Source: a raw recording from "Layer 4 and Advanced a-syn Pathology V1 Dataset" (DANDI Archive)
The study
Alpha-synuclein preformed fibrils, which seed Lewy-like aggregates, were injected into mouse primary visual cortex (V1), and neuronal calcium was imaged there in vivo: in layer 4 at 3-6 months after injection, and in another mouse line at a later stage.

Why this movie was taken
It is one of many runs collected to follow V1 activity after injection. This is a spontaneous activity run in live Scnn1a-Cre:GCaMP8s mouse 1238, 4 months after injection; whether it received fibrils or was a control is not stated. GCaMP8s, mainly in layer 4 excitatory neurons, brightens when they fire; it does not label aggregates. Two-photon imaging of one plane. Left: fluorescence at fixed contrast. Right: the same field as dF/F above each pixel's 30th percentile in this clip, black 0% to white +105%; fine speckle is noise, embossed edges are tissue motion. Raw rate 10 Hz; four raw frames averaged per movie frame (0.4 s), so faster events are blurred. The clip covers 59.6 s (raw frames 1986-2585 of 3000), with its clock set to 0 s at the excerpt start. Frames were rigidly aligned, smoothed and downsized; orientation may be altered. Scale not recorded. It was not chosen for its content and may be uneventful.

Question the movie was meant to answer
Without a designated visual stimulus, which cells in this V1 field change in calcium signal, how often, and are the changes shared between cells?

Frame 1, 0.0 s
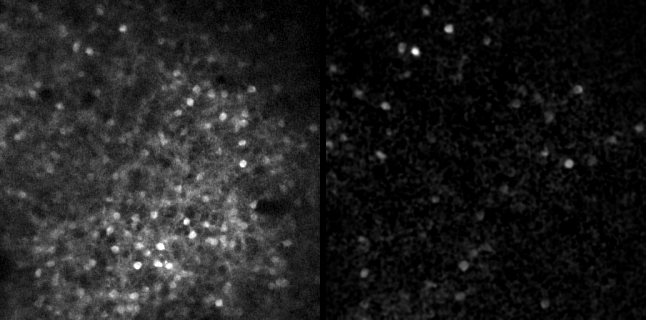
These are excitatory neurons of mouse V1, mainly layer 4, the layer that receives the main visual input from the thalamus and amplifies it through recurrent synapses before passing it to the upper layers. Without a designated stimulus, such cells still fire, driven by thalamic input, local recurrence and brain state. Each spike opens voltage-gated calcium channels, and GCaMP8s in the cytoplasm brightens as calcium enters, then dims as it is pumped out. The run asks which cells fire, how often and whether they fire together. In other work, fibril-seeded alpha-synuclein disturbs synapses and activity, but this mouse's treatment is unknown and aggregates are unlabelled.

Labelled somata are packed most densely through the lower and central tissue and thin out toward one upper corner, probably from uneven expression or a tilted plane. The dark gaps are probably blood vessels. Raw brightness mixes expression with resting calcium: several of the brightest somata in the dense cluster barely exceed their own baseline in dF/F. At this moment activity is sparse: one or two dozen scattered cells are elevated, most strongly a few near the upper edge, while most of the population and the surrounding neuropil stay near baseline. A single frame cannot show whether these cells started together.

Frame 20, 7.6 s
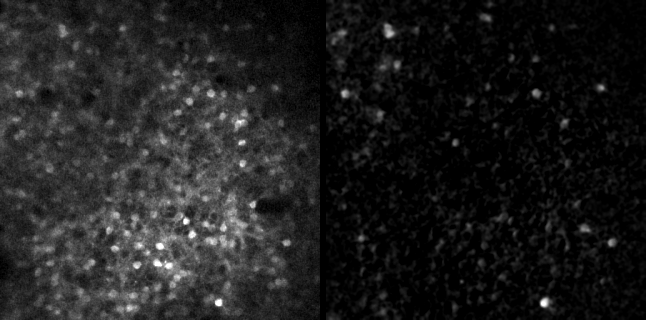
The active set turns over cell by cell, while the population as a whole stays sparse. Of the two neurons near the upper edge that were strongest at the start, one fades steadily and has nearly cleared by about 4.4 s; the other dips to about 20% by 2.4 s but rises again to near 50% between 3.2 and 4.8 s, so it has probably fired a second bout. The bright cell beside the right-hand column of somata fades by 4 s. Others take over at different times: one cell in the upper centre-right rises from about 5.6 s, peaks at 6.4 s and is already dimmer now, while two on the upper left brighten mainly at the end. A cell at the lower edge rises at 2.0 s, sags by 6.0 s, then jumps to the strongest signal by 7.2 s. GCaMP8s decays faster than that after a brief burst, so this cell is probably firing repeatedly, with a fresh burst near 7 s.

Sharing is limited. A brief diffuse brightening at 2.0 s comes with about ten modest somatic rises, and several cells along the upper left edge are elevated together from about 4 to 6.4 s, with a faint neuropil rise at 5.2 s. Both may reflect common synaptic input. The embossed texture in the lower tissue is probably slight motion.

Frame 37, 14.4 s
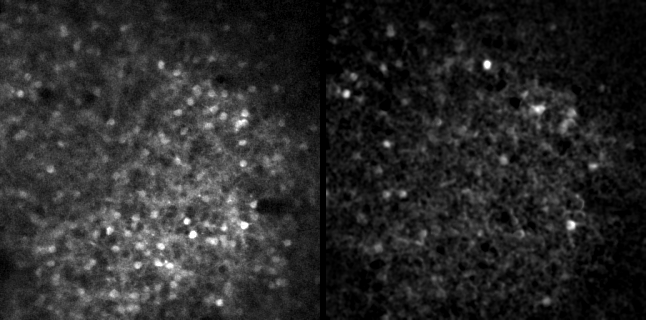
The active set keeps turning over while a few cells hold their calcium high. The lower-edge cell stays bright to about 11 s, then declines to about a quarter of its peak, ending roughly nine seconds of probable repeated firing. A cell at the far left remains elevated throughout, and its upper-left neighbours dim together after 12 s, so that group may share a slowly varying input.

Briefer groups suggest sharing. Between 8.8 and 9.6 s about a dozen cells step up, including a short oblique row on the lower left that peaks near 10 s and is fading by 12 s, several cells on the lower right and a few near the top. Then a few cells of the right-hand column light up from 12 s, one fading at once and two peaking at 12.4-12.8 s and still raised at 13.2 s. At 8.8 s a thin process, probably a dendrite, joins one small soma as both brighten.

At 14.4 s the neuropil rises by about 10%, most strongly (13-15%) around the upper-right somata, as several separate cells turn on within two or three frames. Somata that look like dark holes keep about their usual raw fluorescence, so they are quiet cells outlined by brighter neuropil. The rise is therefore probably shared synaptic and dendritic activity, though slight motion cannot be excluded.

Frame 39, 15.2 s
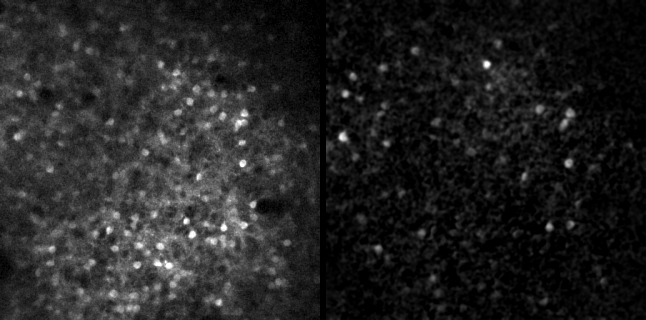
The diffuse rise at 14.4 s decays over about 1.5 s, leaving discrete active neurons on a quiet neuropil. Around the upper-right somata it is still at its height at 14.8 s, has lost about 40% by 15.2 s and is gone by 16.0 s, a course that fits a brief shared input followed by calcium clearance. In other cortex, neuropil calcium follows the local field potential (PMC9950142), so summed synaptic and dendritic activity is the likely source. The upper-right somata stay elevated and become sharply defined once the haze clears, so their calcium signals are probably real.

Recruitment is staggered even among neighbours. A cell farther down the right-hand column appears at 14.8 s and strengthens by 15.2 s. Near the dark vessel-like gap, one soma dims steadily as the cell beside it brightens. A far-left cell becomes one of the strongest in the field by 15.2 s, while the bright cell above it has faded since 14.4 s. The strong upper-centre cell remains high, either still firing or slowly clearing calcium. The right-hand column was also active near 12 s, so its cells may share intermittent input. About a dozen cells turned on between 13.6 and 14.8 s, but their unequal timing argues against one fully synchronous burst.

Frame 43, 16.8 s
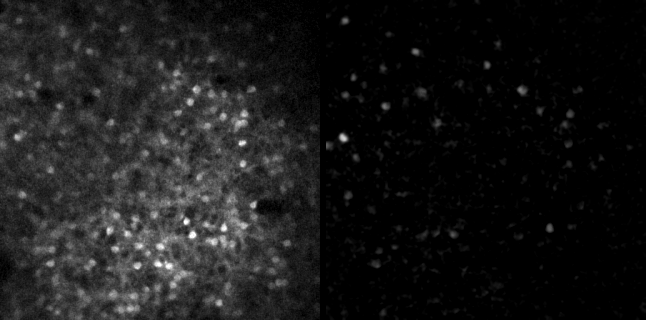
The cells recruited earlier are now mostly clearing calcium, and a few neighbours take over. The strong upper-centre neuron dims steadily from 15.2 s, which favours declining firing plus calcium clearance over the continued firing left open earlier. The right-hand column also fades, though unevenly: its lower bright cell drops mainly after 16.0 s, just as the cell above it rises at 16.4 s and then weakens.

At 16.4 s several upper-right somata brighten within the same frame, but only one, at upper centre-right, strengthens further by 16.8 s. They may share a brief input that drives them unequally; 0.4 s averaging cannot establish synchrony. On the upper left, one soma near the corner appears at 16.0 s and another grows through 16.8 s, while the far-left cell stays strong, probably from repeated firing.

The whole dF/F background also darkens at 16.8 s, so a slight focal shift may exaggerate the weaker cells' fading.

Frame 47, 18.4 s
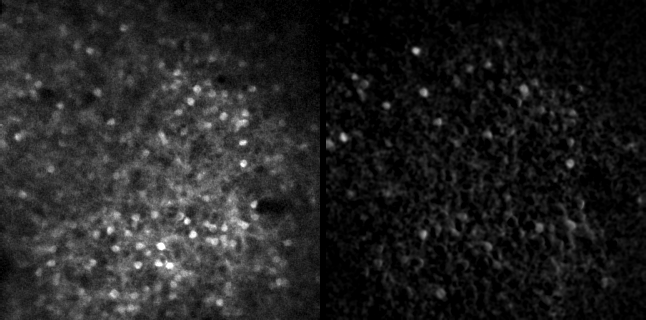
Firing passes between close neighbours rather than recruiting them together. In the right-hand column, the top active soma fades after 16.8 s, the one below peaks near 17.6 s, and the next appears at 17.6 s, peaks at 18.0 s and is still high. This staggering again suggests intermittent shared input that drives each cell differently, though three cells cannot establish spread along the column. To the lower left of the vessel-like gap, one soma clears its calcium by 17.6 s as the cell beside it rises.

Activity on the upper left lasts longer. One soma strengthens to about 17.6-18.0 s and stays bright, its lower neighbour also grows, and the far-left cell remains strong, probably from repeated firing, while the corner cell fades.

The texture that spreads at 18.4 s, beginning at lower right by 18.0 s, is sideways tissue motion: somata gain crescent edges and dark holes. The tissue also brightens overall by about 6% from 18.0 s, which a sideways shift alone cannot do, so a weak shared neuropil signal may lie beneath it. Without matching onsets in many somata, it is not evidence of a population burst.

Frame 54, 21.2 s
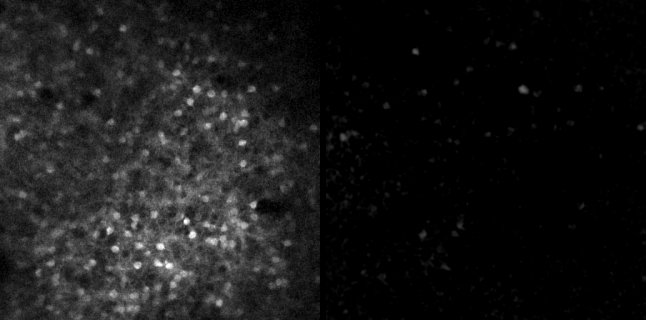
One upper centre-right neuron fires a strong burst, then the field quietens. Its soma, already modestly raised at 18.4 s, jumps to the strongest signal by 18.8 s, dims markedly by 20.0 s and stays weakly elevated at 21.2 s. The fast rise and slower fall fit brief spiking followed by calcium clearance, with the remaining signal perhaps from slow clearance or a little further firing. A central soma also peaks around 18.8-19.2 s and is nearly gone by 20.0 s, while the last right-hand column cell is already fading. Faint neuropil around the upper right at 18.8 s permits shared input, but most neighbours do not join.

The far-left cell stays strong through 20.0 s, then drops, ending several seconds of probable repeated firing; the upper-left soma persists more weakly.

By 21.2 s even background speckle has vanished from dF/F. A field-wide dimming this uniform may reflect a focal shift as well as reduced neuropil activity, so it does not prove population silence.

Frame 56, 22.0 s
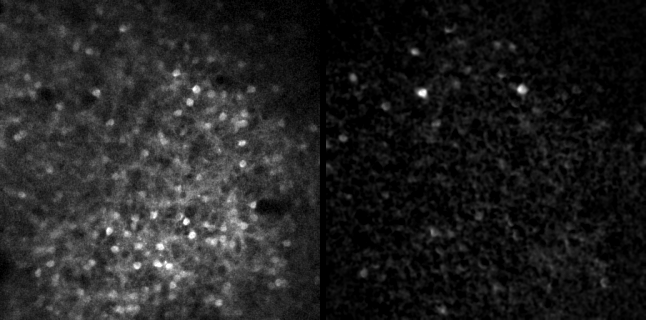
Two separated neurons raise their calcium together while the rest of the population stays sparse. A soma beside one of the small vessel-like gaps on the upper left, barely visible at 21.2 s, rises sharply by 21.6 s and strengthens further by 22.0 s, also standing out in raw fluorescence, so it has probably fired a fresh burst. The upper centre-right neuron rises again over the same frames; slow clearance from its 18.8 s burst cannot explain that, so renewed firing is likely. The matching times could reflect shared input or a change in brain state, but one coincidence between two cells, averaged over 0.4 s, proves neither. Another upper-left soma brightens weakly by 22.0 s, while the one near the upper edge stays modestly raised.

The dF/F background returns across the field as fine, partly embossed texture with few discrete somata. The layout and sharpness of the tissue do not visibly change, so a weak return of neuropil activity is possible as well as tissue movement. Either could slightly inflate the smaller rises.

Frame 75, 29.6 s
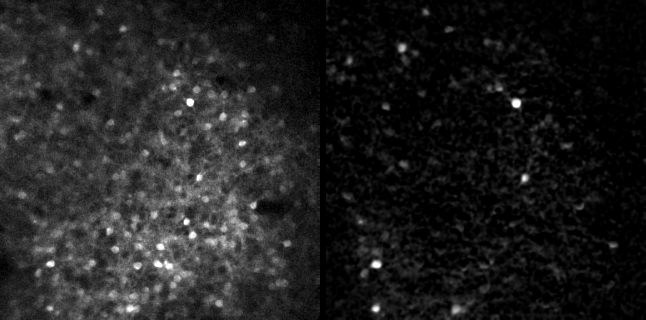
The two neurons that rose together at 22.0 s keep tracking each other for several seconds before a new set replaces them. Both are strong at 22.8-23.2 s, sag together near 23.6-24.0 s, recover at 24.4-24.8 s, and fade together from about 26.8 s to near baseline by 29 s. Such parallel courses in separated cells suggest a common slow input or brain state, although only two cells show it this closely.

Their recovery is part of a small shared step. From 24.0 to 24.4 s a close neighbour of the upper centre-right cell jumps from baseline, a cell near the upper left corner and another below the gap-side cell strengthen, and two cells in or near the right-hand column turn on. The neighbour steps up again, becomes the strongest cell by 27.2 s and is still high. GCaMP8s would largely decay over that time, so it is probably firing repeatedly.

Other cells start separately. On the lower left, one soma brightens between 25.6 and 27.2 s, and another at the lower edge follows by 28.4 s; both persist, as does an upper-left soma that strengthens over the same seconds. A central soma jumps up at 29.2-29.6 s, suggesting a fresh burst. These later staggered onsets argue against a population-wide event.

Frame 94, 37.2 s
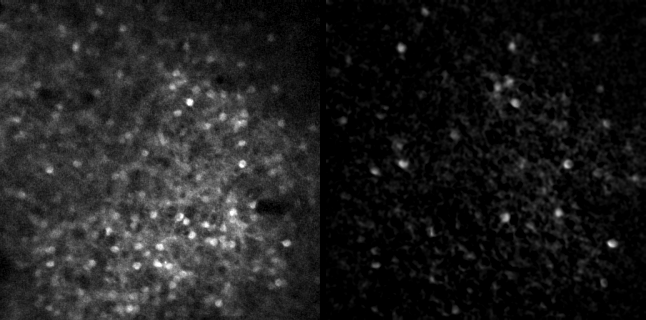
The long-firing neurons wind down and a new scattered set takes over. The neighbour that became strongest at 27.2 s stays near its peak through 34.8 s, then dims by 36.0 s, so its probable repeated firing lasted many seconds. A close companion is strong at 30.8-32.0 s but fades sooner: the two overlap without matching. The lower-left and lower-edge cells decline together after 32 s despite staggered onsets, perhaps losing a common slow input.

Other cells fire in separate bouts. The central soma nearly clears its calcium by 32.0 s, then rises again at 33.6-34.8 s; the cell near the right edge dims at 34.8 s and recovers by 36.0 s.

By 37.2 s, a right-hand column cell, a soma beside the large vessel-like gap and one in the dense cluster have brightened, with faint mottled neuropil around the first two. Shared input is possible, but tissue motion, evident as embossing at 36.0 s, may contribute.

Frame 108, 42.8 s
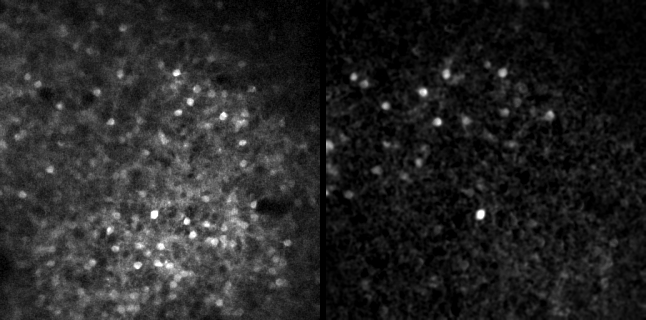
Neurons across the upper tissue now raise their calcium together, one of the clearest shared events so far. About ten somata, most near baseline at 40.8 s, are bright by 42.0 s, reaching from the upper left past a small vessel-like gap to the upper right. A few lead at 41.2 s, most step up at 41.6 s, and nearly all are at or near peak at 42.0 s. They are compact and several also brighten in raw fluorescence, so focal motion alone is unlikely. A common thalamic or cortical input, or a brief change in brain state, probably raised their firing over about a second, rather than in one instant.

Their courses then diverge. By 42.8 s one upper centre-right cell has dimmed sharply, while several upper-left cells stay strong or strengthen. A soma in the dense cluster, only moderately raised through 42.0 s, more than doubles at 42.4 s to become the brightest in the field, suggesting a later burst. Most of the dense lower population does not join, so the event is broad but selective.

Before this, the set active at 37.2 s had largely cleared by 40.8 s. The diffuse upper-left rise at 39.2 s, gone by 40.0 s, could be neuropil input or motion.

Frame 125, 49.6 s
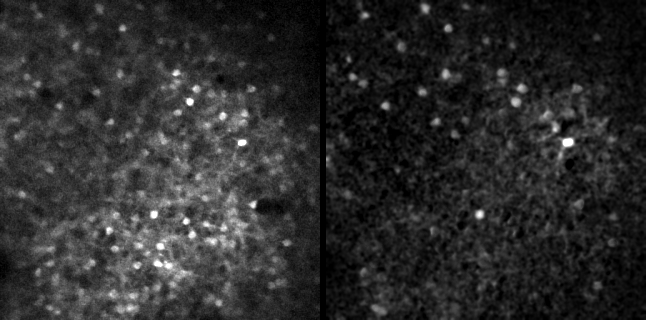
The shared upper-tissue event decays into a long, uneven tail. Several upper-left neurons stay raised for over five seconds and are weaker by 49.6 s. That outlasts GCaMP8s decay after one brief burst, so a slow input or brain state probably keeps them firing. Upper-edge neurons join in turn, one from about 43.6 s and others from 47.2 s, so recruitment is not simultaneous. The dense-cluster neuron never clears: it sags near 44.8 s, is back at its ceiling by 46.0 s and is still high, suggesting renewed bursts rather than the single burst implied earlier.

Other neurons fire more briefly. One in the cluster beside it rises only from 44.8 to 46.0 s. The neuron beside the large vessel-like gap rises from 46.0 s, peaks near 47.2 s and has lost more than half its signal by 49.6 s.

At 49.6 s a right-hand column neuron, near baseline at 48.4 s, becomes the brightest in the field. Thin processes, probably its dendrites, light up beside it, and its raw brightening supports a strong burst. The soma just below only looks dark: its raw fluorescence barely changes, so it is a quiet cell outlined by neuropil that has brightened by about 15% around it. That local haze is probably dendritic and synaptic activity.

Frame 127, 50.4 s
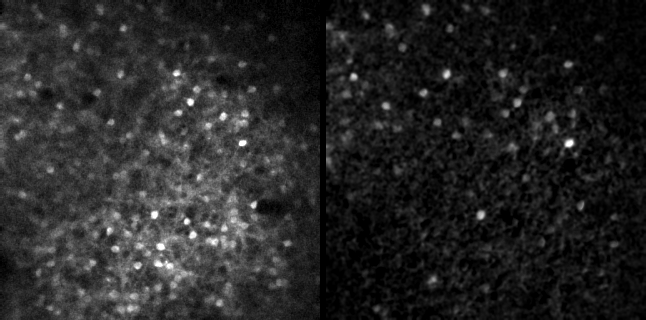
The right-hand column neuron remains the strongest cell as the haze and thin processes around it fade. Its signal is still near the top of the display at 50.4 s, and its soma stands out in raw fluorescence too. This supports a genuine burst with calcium still clearing or some continued firing. The soma below it stays as dim as before, so it is simply not firing, and the fading of the dendrites before the soma fits faster clearance from thin processes.

The upper-tissue tail is now diverging between neighbours. A far-left neuron and an upper-centre one strengthen at 50.0 s and stay high, whereas the far-left cell's close companion and two upper centre-right neurons dim. Any shared slow input therefore seems to drive each cell differently. The embossing across the left and lower tissue at 50.0 s means motion could enhance some of these steps.

A soma near the upper right appears at 50.0 s and brightens further by 50.4 s, probably new firing; one at the lower left is clear only at 50.4 s. The dense-cluster neuron declines but stays elevated. Most of the lower population remains near baseline.

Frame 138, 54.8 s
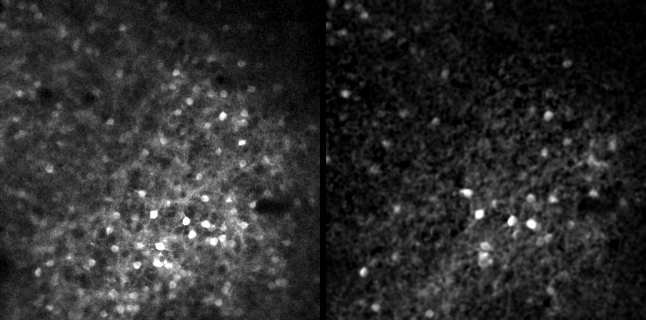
Activity now shifts from the upper tissue into the dense lower cluster, which had largely stayed out of the 42 s event. The upper-left tail thins out. The right-hand column neuron clears about half its calcium by 52.0 s and partly recovers by 54.4 s, while two neurons to its left turn on at 51.6-52.4 s and persist. A lower-edge neuron is bright at 51.2 s and much weaker by 53.2 s, fitting a brief burst followed by clearance.

At 52.0 s two adjoining lower-cluster somata brighten while long thin processes, probably dendrites, extend to either side. The processes vanish by 52.8 s as the somata fade more slowly. Backpropagating spikes could load the dendrites briefly, though a focal shift could also hide them.

Two cluster neurons are modestly raised at 54.0 s and strong by 54.8 s, when about a dozen neurons step up, including the persistent dense-cluster neuron and its neighbour. Their raw brightening supports shared local drive, perhaps recurrent or thalamic. The neuropil rises with them, by about 16% in the lower tissue and half that in the upper, so much of it is probably the same local input; the vessel-like gap looks darker in dF/F but does not dim in raw fluorescence.

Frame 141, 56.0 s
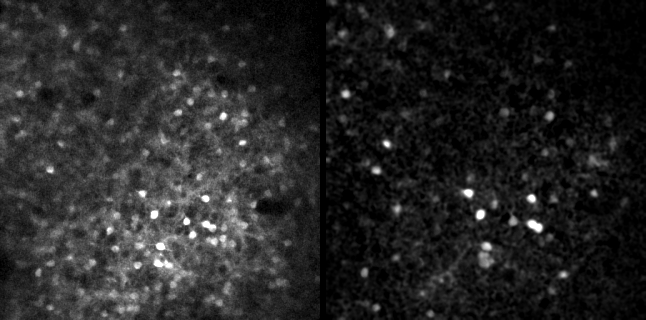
The lower-cluster activity becomes a wider shared event, as more neurons join within one frame and separate soon after. At 55.2 s a soma touching one of the strong cluster neurons jumps from near baseline to a strong signal, the cell above the pair rises, and the one beside the large vessel-like gap brightens. Two neurons far to the left also switch on, and a third near them strengthens. In all, about twenty neurons step up across 54.8-55.6 s, roughly four times the clip's average for so short a window. Such matched onsets across separate cells suggest a common input or brief brain-state change in addition to local recurrent drive, although 0.4 s averaging hides their order.

Their courses differ: the touching pair, the cell above and two other cluster neurons stay bright, while the vessel-side and third left cells dim by 56.0 s. Another cluster neuron fades from 54.8 s. A lower-right soma joins only at 55.6 s.

The neuropil haze weakens by 56.0 s while the strong somata persist, so their signals are not simply part of that haze.

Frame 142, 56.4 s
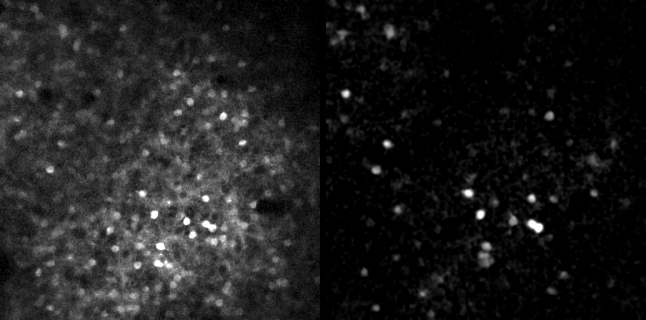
The shared event is now decaying at a different rate in each neuron, and no clear new recruits join in the lower cluster. The touching pair and the two strong neurons to their left remain bright in both dF/F and raw fluorescence. The cell above the pair dims, the upper of the three stacked cluster neurons weakens, and the lower-right soma that joined at 55.6 s loses much of its signal. Neurons that brightened around the same time are thus parting within about a second. This fits a brief common input followed by different amounts of continued firing and calcium clearance. The pair sits at the top of the display range, so a small decline there could be hidden.

The far-left neurons stay high, so the activity still spans distant tissue. A thin process in the lower cluster, probably a dendrite, disappears as the background darkens field-wide. Falling neuropil activity could contribute, but a slight focal shift may exaggerate the weaker cells' fading.

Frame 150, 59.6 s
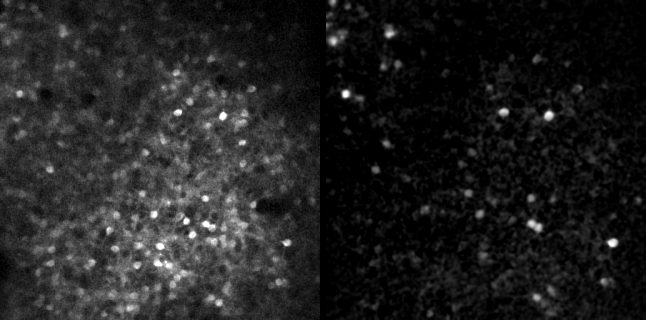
The shared lower-cluster event decays over about three seconds, while firing restarts in other neurons one after another. The touching pair and the two strong neurons to their left dim gradually but remain above baseline at 59.6 s, fitting calcium clearance with perhaps some residual firing. Of the far-left neurons, one stays strong while the other two fade, and two upper-left cells climb through the last seconds.

A lower-right neuron appears faintly at 58.0 s, peaks near 58.4 s and is dim by 59.2 s, when a neuron below the large vessel-like gap turns on strongly. At 59.6 s one upper-centre neuron jumps from near baseline just as its already active neighbour brightens again. Raw brightening supports fresh bursts, but this last pairing is too brief to prove shared input.

A thin process in the lower cluster, probably a dendrite, brightens again at 56.8 s, more than twice as much as the tissue beside it, and then fades; renewed dendritic calcium or a focal shift could explain this. Across the clip, sparse, staggered bouts dominate. The shared step near 55 s is the clearest; smaller ones near 9, 14 and 42 s also recruit only selected neurons.

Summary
Layer 4 excitatory neurons in V1 combine thalamic input with recurrent excitation. When they fire, calcium enters and GCaMP8s brightens, then dims as calcium is cleared. Activity here was mostly sparse and scattered, and the active set turned over every few seconds. Some neurons gave brief bursts, such as an upper centre-right cell at 18.8 s. Others stayed high for many seconds, probably by repeated firing: a lower-edge cell from 2.0 to 11 s, an upper centre-right neighbour from 24.4 to about 35 s, and a dense-cluster neuron from 42.4 s to the end. The strongest shared event came at 54.8-55.2 s, when about twenty neurons, mainly in the lower cluster with a few at the far left, stepped up together and then decayed separately. Smaller groups of about a dozen stepped up near 9, 14 and 42 s, the last in the upper tissue with an uneven tail past 49 s. Shared thalamic or cortical input, or a change in brain state, could drive these. Most neurons joined none of them. The neuropil brightened with the 14 and 55 s events, most strongly near the recruited cells.

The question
The movie answers it partly. The active cells are discrete somata across the whole field, but a minority at any moment; the sets at 0.0, 16.8, 29.6, 50.4 and 59.6 s differ greatly. Of about 130 somata with a large, fast rise, just over half show one and most of the rest two or three in the minute. The dense-cluster neuron surges at 42.4, 46 and 54.8 s without clearing between, and the central soma rises at 29.6 and 33.6 s. Exact rates need traces for every cell. Sharing is selective: the 55 s event clearly exceeds what unrelated cells would produce by chance, while the groups near 9, 14 and 42 s are borderline. Two separated upper cells also rose and fell in parallel from 22 to 29 s, gaining several partners at 24.4 s. Staggered onsets at 14.8-18.0 s and 25.6-29.6 s argue against population-wide synchrony. Averaging over 0.4 s hides onset order, and sideways motion (as at 18.4 s) adds texture to the neuropil. Treatment is unknown, so no effect of fibrils can be inferred; one clip from another mouse, also of unstated treatment, shows a similar brief shared event.

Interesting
1. *Multi-second bouts.* Some neurons stay high far longer than one brief burst should last. This could mean sustained firing, or slow calcium clearance, which would matter if pathology were present. The duration is clear; the cause is uncertain. Cell-attached recording during imaging, in fibril and control mice, would separate them.

2. *Events with different territories.* The 42 s event favours upper tissue, the 55 s event the lower cluster, and the neuropil rise at 14 s the upper right. They may reflect separate subnetworks or inputs; in other cortex, neuropil calcium follows the local field potential (PMC9950142). Confidence is moderate for the pattern, low for the explanation, with one example of each. Correlations across the full run against shuffled data, with motion regressed out and with running, pupil and retinotopic maps, would test this.

3. *Bright but steady somata.* Several of the brightest dense-cluster cells barely change in dF/F. They may express more sensor, hold high resting calcium, or fire steadily, which the baseline would hide. The steadiness is fairly clear; the cause is not. Lifetime-based calcium imaging or targeted recording, then locating aggregates in the same cells, could decide.

